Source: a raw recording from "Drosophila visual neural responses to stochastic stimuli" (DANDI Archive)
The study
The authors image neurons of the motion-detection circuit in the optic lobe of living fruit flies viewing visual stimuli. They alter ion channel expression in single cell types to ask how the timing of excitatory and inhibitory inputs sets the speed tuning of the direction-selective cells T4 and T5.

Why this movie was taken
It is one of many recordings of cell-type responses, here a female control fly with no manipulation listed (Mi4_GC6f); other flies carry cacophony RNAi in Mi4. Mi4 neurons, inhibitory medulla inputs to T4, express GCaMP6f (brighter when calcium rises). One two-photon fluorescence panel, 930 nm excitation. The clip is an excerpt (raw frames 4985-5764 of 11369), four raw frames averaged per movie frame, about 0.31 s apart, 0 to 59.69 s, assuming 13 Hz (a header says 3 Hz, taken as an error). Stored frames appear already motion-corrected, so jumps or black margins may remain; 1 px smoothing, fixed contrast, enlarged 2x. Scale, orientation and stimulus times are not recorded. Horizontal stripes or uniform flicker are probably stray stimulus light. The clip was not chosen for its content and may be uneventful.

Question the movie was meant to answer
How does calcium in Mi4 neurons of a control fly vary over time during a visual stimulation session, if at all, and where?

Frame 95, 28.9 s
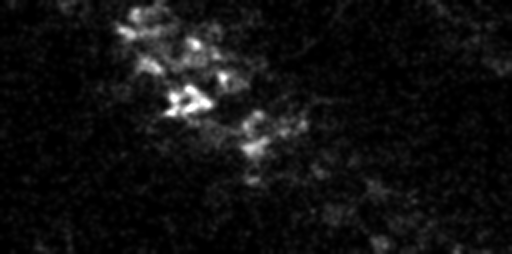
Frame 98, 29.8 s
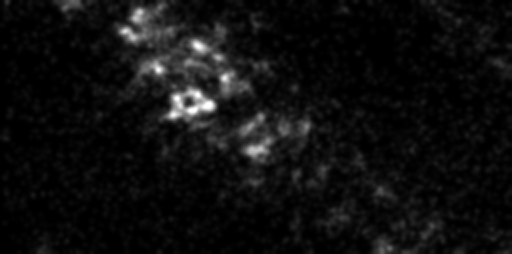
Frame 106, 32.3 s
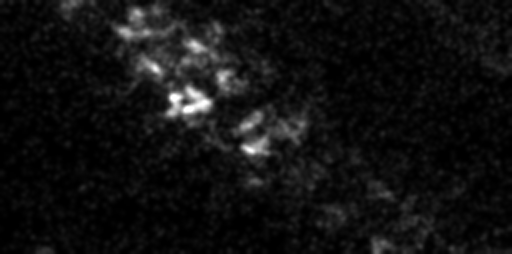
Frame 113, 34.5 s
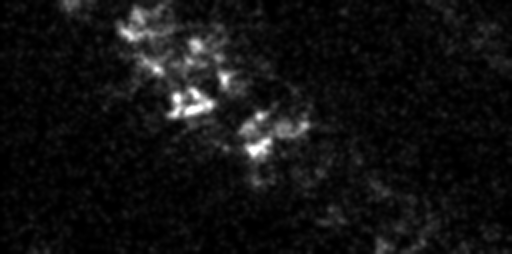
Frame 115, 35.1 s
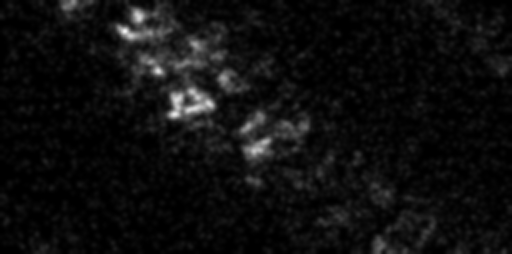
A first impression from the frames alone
One band-wide collapse of Mi4 signal within about a second, with layout preserved. Seen: arbors that mostly vary separately all drop between 34.2 and 35.4 s, to roughly half their level by the earlier notes. They are still weak at 35.7 s. The ring keeps its loop and no clear new set of branches replaces the lost signal. Established: GCaMP6f can dim within hundreds of milliseconds once entry falls, and Mi4 depolarises to brightening. Inference: a shared calcium fall, from loss of bright input across columns, a common inhibitory or state signal, or reduced synaptic drive after the preceding high period. The bouton opens into a faint loop and the lower cluster changes form, so an axial jump is not excluded. It is the only fall of this extent in the minute.

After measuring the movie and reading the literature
One shared Mi4 dimming, cause not settled
Once in a one-minute recording from inhibitory visual neurons of one fly, 12 of 14 measured branches dimmed together within about a second and mostly recovered over three seconds; this began close to an apparent switch in the visual stimulus, but what caused it was not tested.

What caused this event cannot be tested with the files available: there is no stimulus log, behaviour record, structural label or z-stack. The one available test, repetition at equivalent stimulus switches, went mostly against the leading explanation.

Mi4 cells are GABAergic, light-ON inputs to the motion detector T4. In this control fly their arbors mostly vary separately (mean r 0.16 outside the event). Once in the minute, 12 of 14 measured arbors fall by more than a quarter between frames 112 and 116. The pooled signal drops to 0.57, stays near 0.7 for two seconds and is almost back by frame 125. Shuffling group traces in time does not reproduce it (p = 5e-5).

The first reader's account needs narrowing. The lower-right arbors hold their level. They may simply be inactive, but they rule out a laser or detector dip. Only 3 of 14 arbors are at their own minimum, and the lower cluster falls from a high. In-plane movement, partial frames and bleaching are excluded. Axial movement or tilt is not: pattern correlation is at the low edge of the clip, although nothing brightens in exchange. Averaging and display could not have made the dip. The excerpt is 7% of the recording, so its rarity is unknown.

A clue lies in the dark background, which alternates between noisy and quiet every 10 s here and in four of five other movies. I infer flicker followed by steady light. The switch to quiet is fitted at frame 114-115, even without the event's own cycle, and the fall begins there. Lost visual drive would fit Mi4 voltage following luminance.

But only 1 of 6 switches in the clip gives the large fall. Three others give dips of about 15%, a depth that follows 21% of arbitrary frames; two give none. At 16 switches in three other movies none matches, and in rec_15983217 all five bring a rise. A fourth movie falls at four of five switches but is too unstable to use. Background brightness does not predict the dip. I therefore put a stimulus-linked fall at about 35%, a state change at about 30% and axial movement at about 25%.

The nearest result I opened is Mi4 voltage following luminance. What is left as new is one unexplained shared dip in one fly. The source paper could not be read. Aligning the raw 13 Hz traces to every switch in the 14.6-minute recording would be the decisive next step.

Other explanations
Behavioural or neuromodulatory state, with the stimulus edge a coincidence (about 30%). For: one-off, shared across arbors that otherwise vary separately, slow recovery; Mi4 is reported as octopamine-modulated (citing work not opened). Against: meets the edge; lower-right arbors unaffected; no behaviour data.

Axial or tilting tissue movement (about 25%). For: pattern correlation low in frames 116-121; the arbors that hold lie at one end. Against: no in-plane jump, sharpness unchanged, nothing brightens, bright and medium pixels scale alike (0.59-0.61). Not excluded.

Laser or detector dip (<3%): lower-right arbors hold.

Bleaching: excluded by recovery.

Chance overlap of independent falls: p = 5e-5. The remainder is unknown causes.

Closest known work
Nearest opened: PMC8891015 (passages). Mi4 voltage is positively correlated with luminance under white noise. Same cell; single-cell voltage, no population event. What is left as new is one unexplained shared dip in one fly.

PMC6823504 (passages): full-field binary flicker, two-photon at ~13 Hz, Mi1 voltage and glutamate. Similar experiment; different cell and sensor; no shared dip in the passages read.

PMC9651947 (passages): shared gain across visual projection glomeruli falls with walking. Similar shared suppression; different cells; behaviour measured.

PMC6845231 (passages): states that Mi4 and Mi9 are modulated by octopamine; no Mi4 dip in the passages read.

PMC10168698 (passages): walking raises activity brain-wide; some serotonergic cells inhibited; not Mi4.

PMC13211874 (passages): C2 connects to L5, the main input to Mi4; no Mi4 imaging in the passages read.

PMC9523382 opened for Mi4/T4, no match.

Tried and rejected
Laser dip: rejected by steady lower-right arbors. In-plane motion or blur: rejected. Partial-frame loss: rejected. Background luminance as predictor: no significant correlation in the main movie and no prediction of the dip. Stereotyped response at every switch: not supported, 1 of 6 large here and 0 of 16 in three other movies. Per-arbor locking to 32.5 frames in the main movie: weak, R2 0.00-0.23. Movement-heavy movies rec_15982380, rec_15983212, rec_15982784: too unstable to compare singly. Early phase fits put the switch at frames 112-116 depending on assumed duty; the edge fits give 114-115.

